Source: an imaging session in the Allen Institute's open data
# When the loop ends: shallow VIP cells wake up in visual cortex

A mouse had been watching the same 81-second film for 27 minutes when the screen moved on to different footage. For the next minute its running wheel stayed still. Yet the VIP interneurons nearest the surface of its visual cortex responded within seconds, and about half a minute in they reached twice their average level during movement. They stayed more active for the remaining 24 minutes. Deeper VIP cells joined the surge at about half its size and showed little lasting change.

VIP cells are often treated as one population that tells the cortex the animal is aroused. They did carry such a signal here. But they also differed with depth. Shallow cells tended to rise and fall together and reacted to changes of footage, while the deepest cells were more independent and had their own favourite moments in a film. All of this comes from one session in one mouse, and the key transition happened only once.

## The cells and the experiment

VIP cells, named for the vasoactive intestinal peptide they make, are inhibitory neurons that mainly inhibit other inhibitory neurons. Their best-known targets are somatostatin cells, which restrain the dendrites of excitatory pyramidal cells (Pfeffer et al., 2013). Active VIP cells can therefore release a brake on the local circuit. In primary visual cortex they are recruited by running (Fu et al., 2014). They also favour faint stimuli and can be suppressed by strong contrast (Millman et al., 2020). In trained mice, novel pictures excite them and familiar pictures suppress them (Garrett et al., 2020).

This mouse was a four-month-old female watching passively, with no task or reward. She was head-fixed on a wheel and saw 28 film clips once each over 26 minutes, then one film 20 times in a row, then 27 further clips once each. Whether she had seen any of them before is unknown. Her VIP cells made the calcium indicator GCaMP6f, which brightens when a neuron is active. They were imaged about 9.5 times a second in a column of primary visual cortex 400 µm wide.

Seven planes yielded 92 distinct cells with clear signals. The 45 cells at nominal depths of 50 and 100 µm, presumably in layer 1 and around its lower border, are called upper cells here. The 47 cells at 150–280 µm, in layer 2/3, are called lower cells. An eighth plane, at 390 µm, was too faint to use. The cells at 50 µm vanished together from a third of the images, probably because that dim plane could not always be aligned. Such images would mimic shared activity and are left out.

Activity is given as the percentage by which a cell's fluorescence exceeded its resting level, meaning its level in its quietest moments. Differences are in percentage points. "Still" means that the wheel had not moved for about ten seconds and did not move for the next three, which covered 61% of the session.

## Upper cells step up when the repetition stops

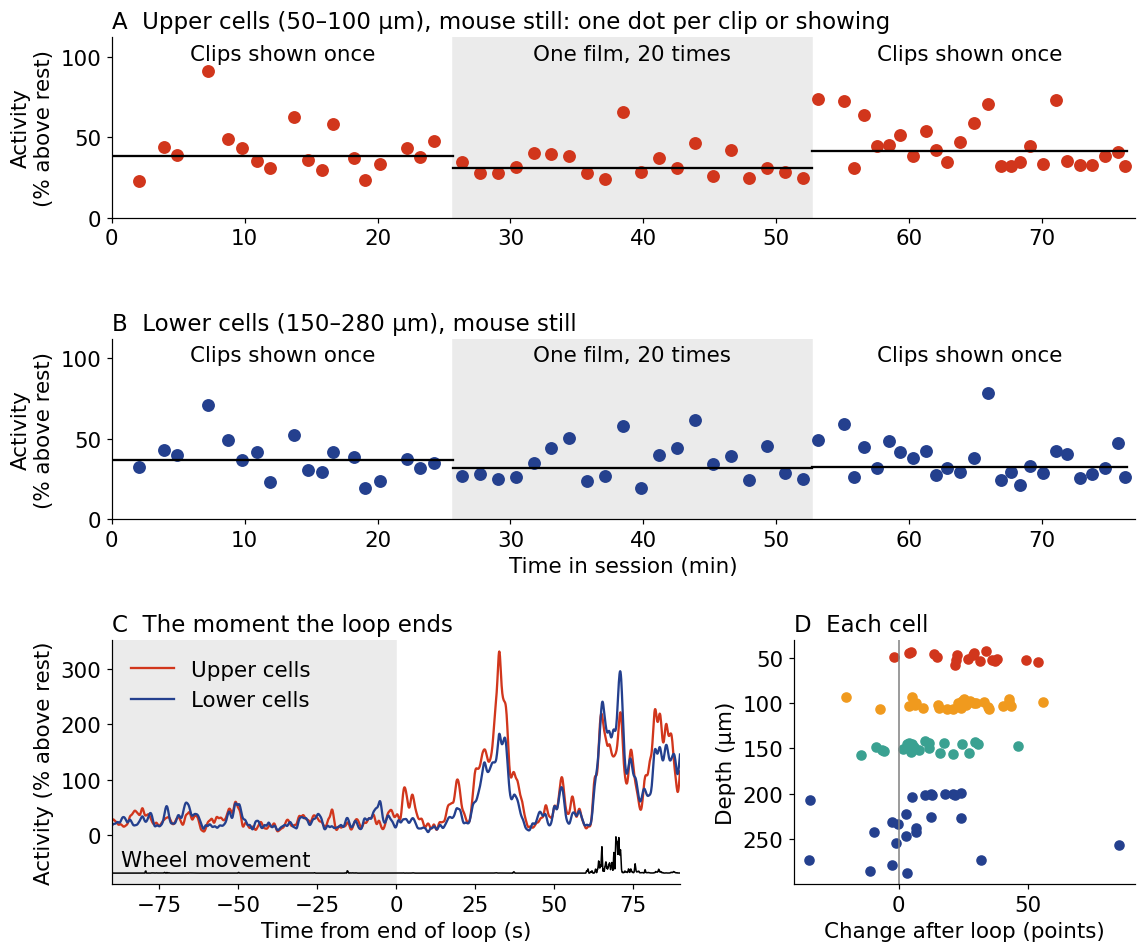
In the last eight minutes of the loop, with the mouse still, VIP cells at all depths were about equally quiet. In the next eight minutes they separated. Cells at 50 µm went from 29% to 55% above rest, and cells at 100 µm from 28% to 51%. The lower cells went only from 31% to 41%, no more than they swung at other times. The two upper planes thus gained about equally, and deeper cells gained less (panel D; rank correlation with depth −0.45).

For 32 of the 45 upper cells, this rise exceeded any comparable rise elsewhere in the session. The same was true of 17 of the 47 lower cells. The upper cells first responded within a few seconds of the switch. They peaked at about 330% above rest 33 seconds in, when the lower cells reached about 180%, and the mouse first clearly moved at 64 seconds (panel C). The upper cells then relaxed slowly, averaging 60% in the first four minutes and 41% in the last eight, close to their level before the loop.

The tissue did drift slowly through the focal planes, but it made no jump at the switch. Of the 18 upper cells that were fading from view, 16 still became more active. The tissue surrounding the cells did not brighten. The rise also survived a much stricter definition of stillness.

Arousal without movement is harder to exclude, because no pupil measurements were available. If the lower cells are taken as a gauge of arousal, it accounts for part of the effect. At matched levels of lower-cell activity, 14 points of the upper cells' 24-point rise remained. Something seems to have reached the upper cells preferentially. One candidate is input to layer 1, where axons from higher cortical areas and higher-order thalamus run, but this session did not record those inputs.

## Repetition is only a partial explanation

The tempting reading is that upper cells signal novelty, and some evidence supports it. Their activity in a typical clip or showing was 38% above rest before the loop, 31% during it and 41% afterwards (the black lines in panel A). The rise after the loop was clear (p = 0.0008), whereas the fall into it was marginal (p = 0.04) and depends on the allowance made for drift. The lower cells gave 37%, 32% and 33%, with no reliable difference. The upper cells' activity was 35% on the film's first showing, like that for the preceding clips, and 28% on the second.

Other evidence fits less well. Several later showings drove the upper cells as strongly as the first. Only the 50 µm cells declined across the loop, from 37% in the first five showings to 30% in the last five, and that trend was also marginal. The peaks that particular scenes evoked showed no overall fading at either depth. And while the mouse was moving, upper cells were about equally active during the loop and after it, at 147% and 157%.

There was also no sign of adaptation over tens of seconds. Upper cells were at least as active half a minute into a clip as near its start.

So 20 showings did not noticeably wear out the visual drive to these cells. What changed was the overall level of the upper cells during stillness. Because only one film was looped, that film may simply have been a weak stimulus for them. My guess is that repetition contributed, and that the overshoot after the loop reflects the end of a long, predictable spell. If so, it would be a faster relative of the difference between novel and familiar pictures that Garrett and colleagues found after days of training.

## Shallow cells act together more than deep cells

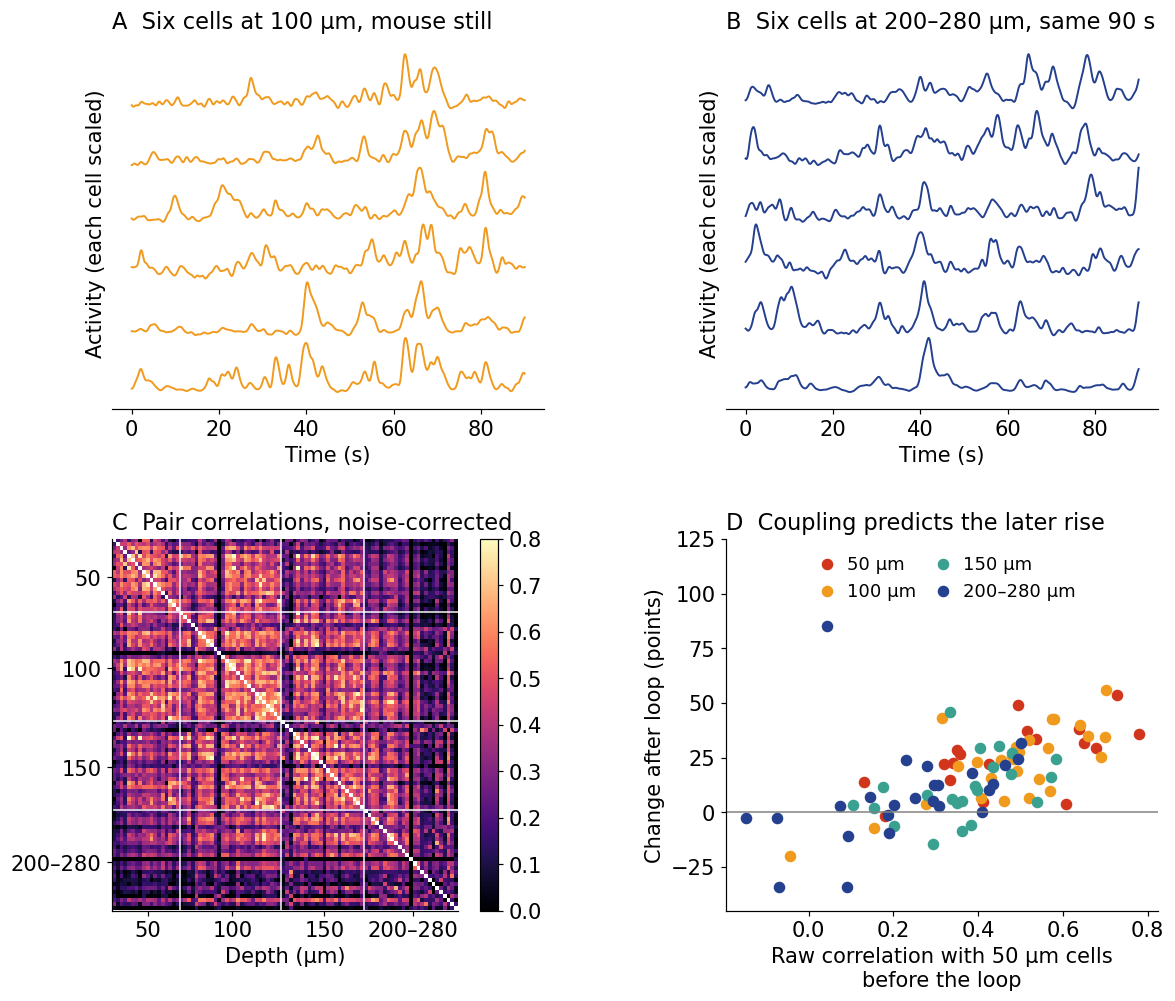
The cells that stepped up were already behaving as a loose group (panel A). With the mouse still, the second-to-second fluctuations of two cells at 50 µm had a median correlation of 0.44, after allowing for measurement noise. The value was much the same at 100 µm (0.47) and 150 µm (0.42), but it halved to 0.22 at 200–280 µm (panel C). The deep cells were not silent. They produced large transients, often at different times from one another (panel B).

The shared activity reached further sideways than downwards. Upper cells more than 300 µm apart were nearly as correlated as those within 100 µm of each other, at 0.38 against 0.43. But their correlation with the deepest cells, only 100–230 µm below, was 0.22.

A shared response to the picture does not explain this. During the loop, the correlation among upper cells was 0.47, and it was no lower without the part that repeated with the film. Nor was it confined to one plane: cells at 50 µm correlated at 0.40 with the separately imaged cells at 100 µm.

Coupling to the shallow cells predicted later behaviour. The more closely a cell followed the 50 µm cells in the first 26 minutes, the more it rose when the loop ended nearly half an hour later (panel D; rank correlation 0.65). This held within each depth group, with values from 0.54 to 0.66. Even a deep cell tended to share in the rise if it was coupled to the shallow group. Depth is thus a rough guide to a property that varies continuously from cell to cell.

The simplest mechanism is a common input that spreads horizontally near the surface, which each cell samples to a different degree. Coupling among the VIP cells themselves could add to it. Anatomy offers a candidate: in barrel cortex, some superficial VIP cells are multipolar, fire in bursts and carry spiny dendrites in layer 1 (Georgiou et al., 2022). Whether those are the cells seen here is unknown.

## Nearly every cell follows the film, with preferences that vary by depth

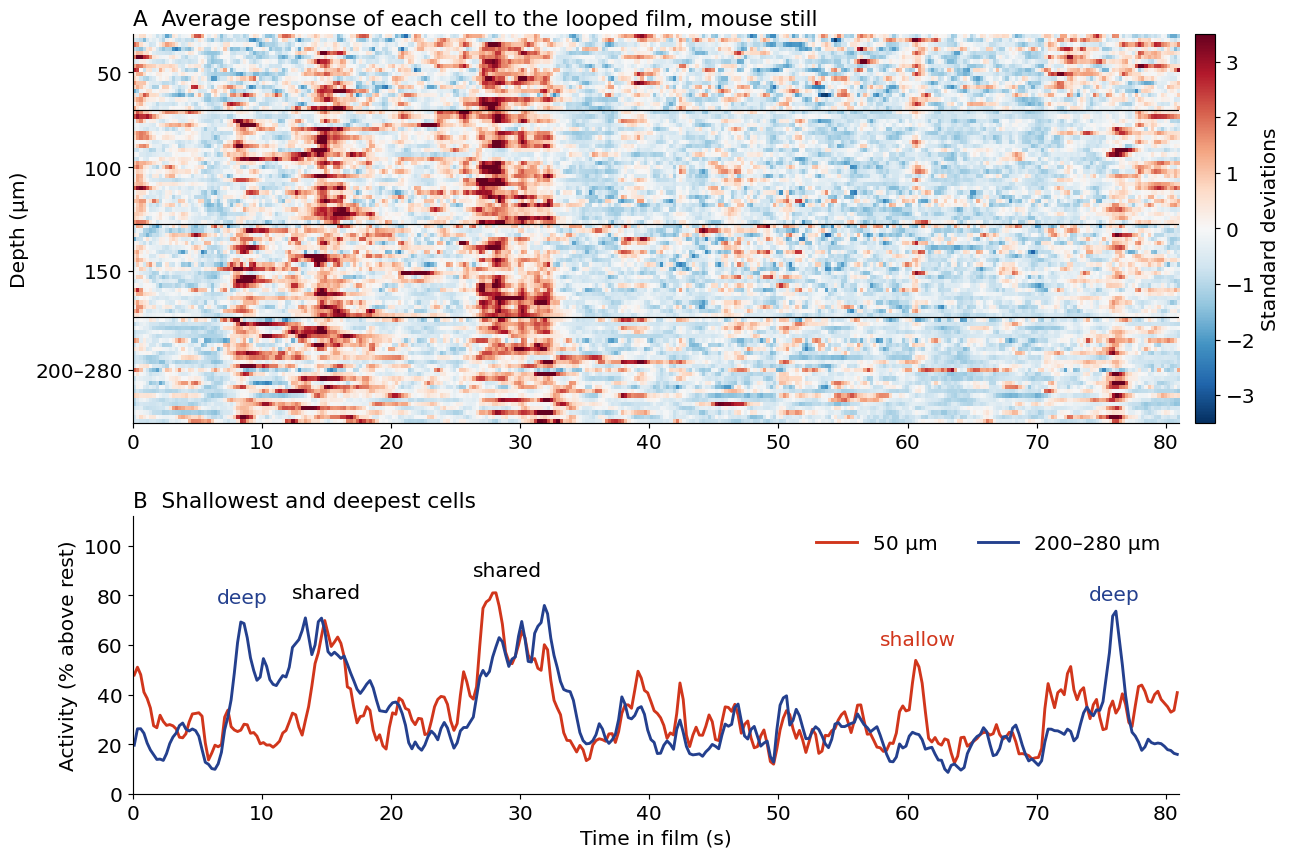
Even with the mouse still, 86 of the 92 cells followed the looped film more closely than chance would allow. The locking was modest: a typical cell's activity on one showing correlated at 0.32 with its average on the others. The best cells reached about 0.7. Wheel movements were only weakly timed to the film. A faint film-locked background glow, probably light from the screen, had a different time course from the cells.

The population did not spread its responses evenly over the film. One shared time course carried about half of the repeatable variation. A passage at 15 seconds reliably excited 44 cells and another at 28 seconds excited 54, whereas long stretches elsewhere evoked little.

Other moments divided the cells by depth. At 8 seconds, the deepest cells rose 38 points above their usual level while the 50 µm cells did not rise at all, and the same split recurred at 76 seconds. At 61 seconds the order reversed, with a smaller rise of 18 points at 50 µm and none in the deepest cells.

Cells kept some individuality at every depth. At 100 µm, a cell's average response correlated at 0.55 with its own on separate showings and at 0.30 with another cell's. The noisier 50 µm cells gave 0.32 and 0.12. The deepest cells were the most consistent with themselves, at 0.59, but resembled one another at only 0.19. Their differences therefore reflect what they respond to, and not just noise.

Cuts between clips gave a separate test, using different footage. Across 42 cuts without movement, cells at 50 and 100 µm rose by 15 points, peaked after about half a second and had largely recovered by 1.3 seconds. Cells at 150 µm rose by 12 points. The deepest cells rose by 6, which was not reliable. The upper cells thus reacted to a change of footage on two timescales, for a second at a cut and for minutes after the loop.

The films themselves were not available, so the effective features cannot be named. Earlier work makes low-contrast passages a reasonable guess for the shared peaks. The private preferences of deep cells could come from sampling a few nearby, selective pyramidal cells.

## A twitch is enough to recruit cells at every depth

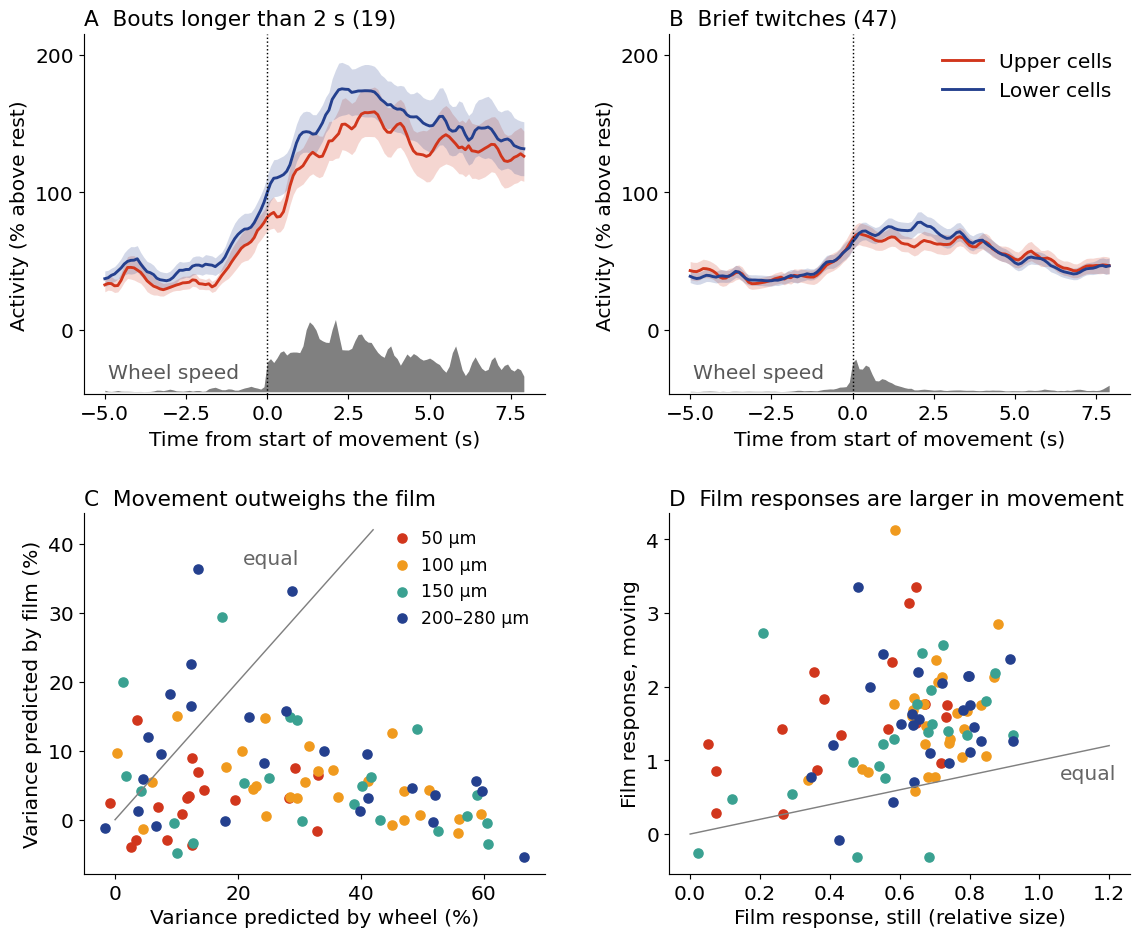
As expected, movement was the strongest influence. It raised the activity of 90 of the 92 cells, taking the population from 37% to 166% above rest. Cells drifting into focus and cells drifting out of it both brightened, which argues against a simple displacement of the tissue.

What stands out is how little movement was needed. This mouse hardly ran. She moved the wheel for 11% of the session, often rocking it back and forth, and went forward faster than 5 cm/s for only 3%. Isolated twitches, which shifted the wheel by a median of 1.3 cm, reliably excited about two-thirds of the cells and nearly doubled population activity, from 38% to 71% (panel B). A twitch lasted about a second, but the response took 4.6 seconds from its start to fall back by half.

Before longer bouts, activity began to climb about a second ahead of clear wheel movement and peaked about three seconds after its start (panel A). An early rise and a long tail suit a change of brain state better than a readout of speed, although postural movements that the wheel missed could also come first. Acetylcholine from the basal forebrain, acting on nicotinic receptors, is the established candidate for this drive (Fu et al., 2014).

In showings of the loop held back for testing, the wheel predicted about a quarter of a typical cell's variance and the film predicted about 5% (panel C). For the population average the figures were 66% and 2%. Still, the film was the better predictor for 16 cells, including 9 of the 25 deepest but only 2 of the 18 shallowest.

## Film responses are larger during movement

Movement did more than add a constant to each cell's fluorescence. The pattern of peaks and troughs that a cell showed to the film during quiet periods reappeared during movement at about twice the size (panel D). The ratio was 2.1, with a 95% interval of 1.5 to 2.9. It was above one in 85 of the 92 cells and was similar at all depths.

A depolarising arousal input could produce this by bringing cells closer to threshold, so that the same visual input yields more spikes. The visual input itself may also grow. Two cautions apply: the estimate rests on about 155 seconds of movement, and the indicator responds more steeply when a cell is already active. In proportion to the cells' raised brightness the ratio was only 1.2 (0.9 to 1.7), so the gain in spikes could be much smaller.

## No cell ignores both film and movement

None of the 92 cells was indifferent to both the film and movement. The six that did not follow the film were excited by movement, and the two that ignored movement followed the film. Movement suppressed none of them. This was not just a property of the brightest cells: among 38 further cell outlines too dim for the main comparisons, 30 were excited by movement and at most one was suppressed. Cells that never fired could still have gone undetected.

The lack of suppression is notable near the surface. Bugeon et al. (2022) found that a presumed layer 1 type of VIP cell is less active during running. All 18 cells at 50 µm here did the opposite, so they probably are not that type.

Whether particular scenes suppress the cells is less clear. Hardly any cell fell while the others peaked. But at each of four dips in the film, around 6, 35, 64 and 70 seconds, between 22 and 33 cells sank reliably below their usual level. With almost no blank screen in the session, these dips could be either inhibition or pauses in excitation, and a steady suppression by film in general would have been invisible.

## What this suggests about the circuit

In this mouse, VIP cells shared one strong signal tied to movement, and beneath it they differed by depth. The upper cells shared part of their activity across at least 300 µm of cortex, and responded to cuts and to the end of the loop. The deepest cells were more independent, each with its own reliable response to the film.

If both groups inhibit somatostatin cells, which this session could not test, they could release the cortex in different ways. The shallow cells might lift inhibition broadly when the visual situation changes, even in an animal that is not running. The deep cells might lift it locally, for particular content. Looping several different films in varied order, while measuring the pupil, would show whether the shallow cells respond to newness itself.

